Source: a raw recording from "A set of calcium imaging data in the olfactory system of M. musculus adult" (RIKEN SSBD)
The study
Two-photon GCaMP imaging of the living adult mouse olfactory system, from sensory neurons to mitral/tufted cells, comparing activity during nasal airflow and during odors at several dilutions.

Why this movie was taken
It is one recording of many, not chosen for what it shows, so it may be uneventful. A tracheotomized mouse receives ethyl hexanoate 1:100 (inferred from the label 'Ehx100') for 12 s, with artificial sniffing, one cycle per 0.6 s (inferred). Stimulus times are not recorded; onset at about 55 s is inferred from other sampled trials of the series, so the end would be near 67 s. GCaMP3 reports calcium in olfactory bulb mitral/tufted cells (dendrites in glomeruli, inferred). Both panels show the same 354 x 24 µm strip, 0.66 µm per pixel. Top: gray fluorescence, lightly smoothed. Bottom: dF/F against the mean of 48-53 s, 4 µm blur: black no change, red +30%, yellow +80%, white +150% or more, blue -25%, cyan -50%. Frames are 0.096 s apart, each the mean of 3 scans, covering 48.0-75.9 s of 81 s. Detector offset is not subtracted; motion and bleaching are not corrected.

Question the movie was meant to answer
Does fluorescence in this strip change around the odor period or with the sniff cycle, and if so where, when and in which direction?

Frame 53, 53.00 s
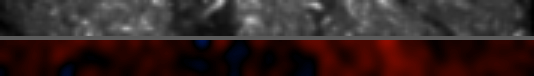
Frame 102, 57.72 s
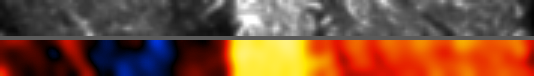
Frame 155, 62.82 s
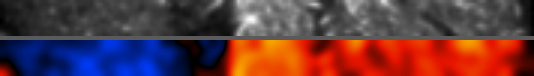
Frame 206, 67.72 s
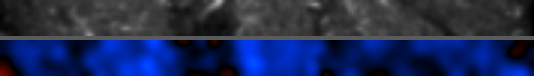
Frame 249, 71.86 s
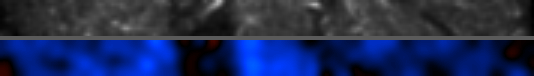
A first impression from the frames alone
The first glomerular field to respond is the first to fail, then sits below its pre-odor level while odor still drives its neighbours. Seen: calcium rises first (about 55.05 s), peaks near 113% above its mean, falls smoothly without sniff pulses to its mean by 57.72 s, then stays about 11-16% low while the near-side fields keep pulsing until about 67 s. Known: fast adaptation to concentrated odor has been traced to the periphery in rats (PMC4585128). Inference: a very sensitive receptor type may desensitize or enter depolarization block, so that even airflow-driven release is lost. Inhibition left by the burst could add. The earlier check found the same collapse in three other trials on this strip, which makes chance or random drift unlikely.

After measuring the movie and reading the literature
Earliest odor-responding bulb region crashes, then partly recovers
In four of four recordings of one strip of mouse olfactory bulb, the patch that lit up first to a strong fruity odor went dark within about three seconds, stayed dimmer than before the odor while its neighbours kept responding, yet slowly regained a small response to each artificial sniff until the odor ended.

What could not be tested comes first: there is no other dose, animal, sensory-axon recording or blocker, so the cause is inferred and the claim covers one field in four trials.

In 4 of 4 trials the left field of mitral/tufted dendrites responds first. In the main movie it passes +40% about 0.09 s before the middle field, peaks at +166%, and is back at baseline by 57.7 s. For the rest of the odor it lies 16-21% below baseline while the middle and right fields stay elevated and pulse with each sniff. Nearly every pixel takes part, offset correction does not alter it, lateral drift is about a pixel, and the gap does not dim. Averaging of three scans and the chosen baseline cannot create a collapse in one field alone.

The word 'fail' needs correcting. After the smooth fall, sniff-locked pulses reappear and grow 2.5-3.4 fold by 66 s, reaching pre-odor size in 4 of 4 trials and clearly exceeding it in one. They drop to noise for about 3-4 s after odor in 4 of 4, while the gap keeps its rhythm, then return from 72 s. Spilled light is unlikely to be the whole source, because the middle field has another phase and does not grow, and the pulses follow the left field's own structure. So the field remains odor-driven. Loss of airflow drive can only be judged after odor, where the middle field shares it in part.

Two measurements went against my first reading. The pulses are earlier in the cycle by 0.10-0.16 s during odor, but stay earlier after it, so phase alone does not prove odor drive. And the left field's slow rise mirrors the middle field's decline (r -0.62 to -0.76), as release from inhibition would predict.

I still favour strong, incomplete adaptation of excitatory input to a sensitive glomerulus (about 50%) over inhibition (about 35%), because suppression outlasts the neighbours' excitation by seconds and glutamate imaging links suppressed mitral/tufted calcium to reduced drive. Habituation work places such loss in the periphery, and resting calcium depends partly on airflow. Depolarization block is not distinguished from ordinary adaptation.

The nearest opened paper, PMC8059884, already describes concentration-dependent adapting and biphasic glomeruli; this is a new case of a known kind. What is left is regrowth of sniff pulses from below baseline and their silence after odor. The likely source paper was not readable and may contain both. Deciding tests: the dilution series, and axon calcium or glutamate imaging in the same glomerulus.

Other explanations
1. Lateral or intraglomerular inhibition recruited by strong activity (about 35% as main cause). For: neighbours stay excited; L's mean rises as M's falls (4/4); sensitivity-linked suppression is described in PMC11908152. Against: suppression continues for about 4-5 s after neighbours drop below baseline (4/4), requiring inhibition lasting seconds; PMC11908152 says its effect is not rapid adaptation. Not excluded.
2. GABA-B presynaptic inhibition of sensory terminals (about 5% alone). M/T suppression persisted under a GABA-B blocker in PMC8578712.
3. Intrinsic M/T afterhyperpolarization after the burst (about 5%). Explains undershoot; explains less well the return of pulses during odor and their loss after it.
4. Focus/motion, bleaching, blood absorption or display (<5%). Shifts of about 1 px, stable texture, flat gap, recovery above baseline at 74-76 s and repetition locked to odor argue against. Axial shift was not measured; a contribution of a few percent is possible.
5. Late L pulses are scattered light from M or the bright left-corner field. Against: M has a different phase, neither source grows consistently, amplitude shows no consistent gradient across L (r -0.14 to 0.12), and it follows L's own local brightness (r 0.42-0.52). Cutting the other way, in main the strip-wise amplitude falls from the left, 7.7 to 2.4%, so partial contamination, especially early, remains possible there.

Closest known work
PMC8059884 (opened): nearest. Same: glomeruli whose inhalation-linked glutamate drive becomes highly adapting at higher concentration, biphasic excited-and-suppressed responses (3.5% of pairs), below-baseline drive with suppressed M/T calcium. Left as new: regrowth of sniff pulses while the mean stays below baseline, and their silence after odor; not in the passages read. It also used a glutamate sensor and 2-4 s odor in its time-course experiments.
PMC4585128 (opened): M/T GCaMP2 in mouse; habituation after 30 s odor attributed to the periphery; cites Lecoq 2009 (rat) for fast peripheral adaptation at high concentration. Tests later pulses, not within-odor collapse.
PMC6666444 Lecoq 2009 (attempted, not open): by title, peripheral adaptation codes for high concentration; likely the direct precedent.
PMC11908152 (opened): sensitive glomeruli are more non-monotonic with concentration; explained by inhibition, explicitly not rapid adaptation.
PMC8474650 (opened): bulb itself contributes to adaptation.
PMC8578712 (opened): GABA-B block leaves M/T suppression.
PMC7198493 (opened): depolarization silencing of sensory neurons, chiefly in OMP-deficient animals.
PMC13116878 (opened): airflow and spontaneous sensory activity sustain resting glomerular calcium.
PMC4672005, PMC5890244, PMC6175855 (opened): M/T change after one sniff; early excitation for the strongest ligand; single-glomerulus activation. None shows this pattern in the passages read.

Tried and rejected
Detector offset as source of the undershoot (unchanged); drift or splicing; scattered light as the whole source of the late pulses. A fixed 1.66 Hz gave slow phase slip, so the clock was refitted from the gap (1.6635-1.6655 Hz) with bootstrap and off-frequency controls. That test weakened two of my own arguments: the phase advance outlasts the odor, and L's slow rise mirrors M's fall. Two earlier script versions stopped with an error when a neighbour did not cross a threshold and were replaced by a check. An unlisted neighbouring file was refused. The last search was refused because the limit was reached, so no dedicated search for within-odor regrowth was completed.
Projection, averaging, excerpting: frames average three scans over 0.096 s, about six per sniff, which blunts pulses but cannot make a field-specific collapse. A pixel-wise baseline of 48-53 s sets the zero; activity before 48 s and after 75.9 s is unseen.

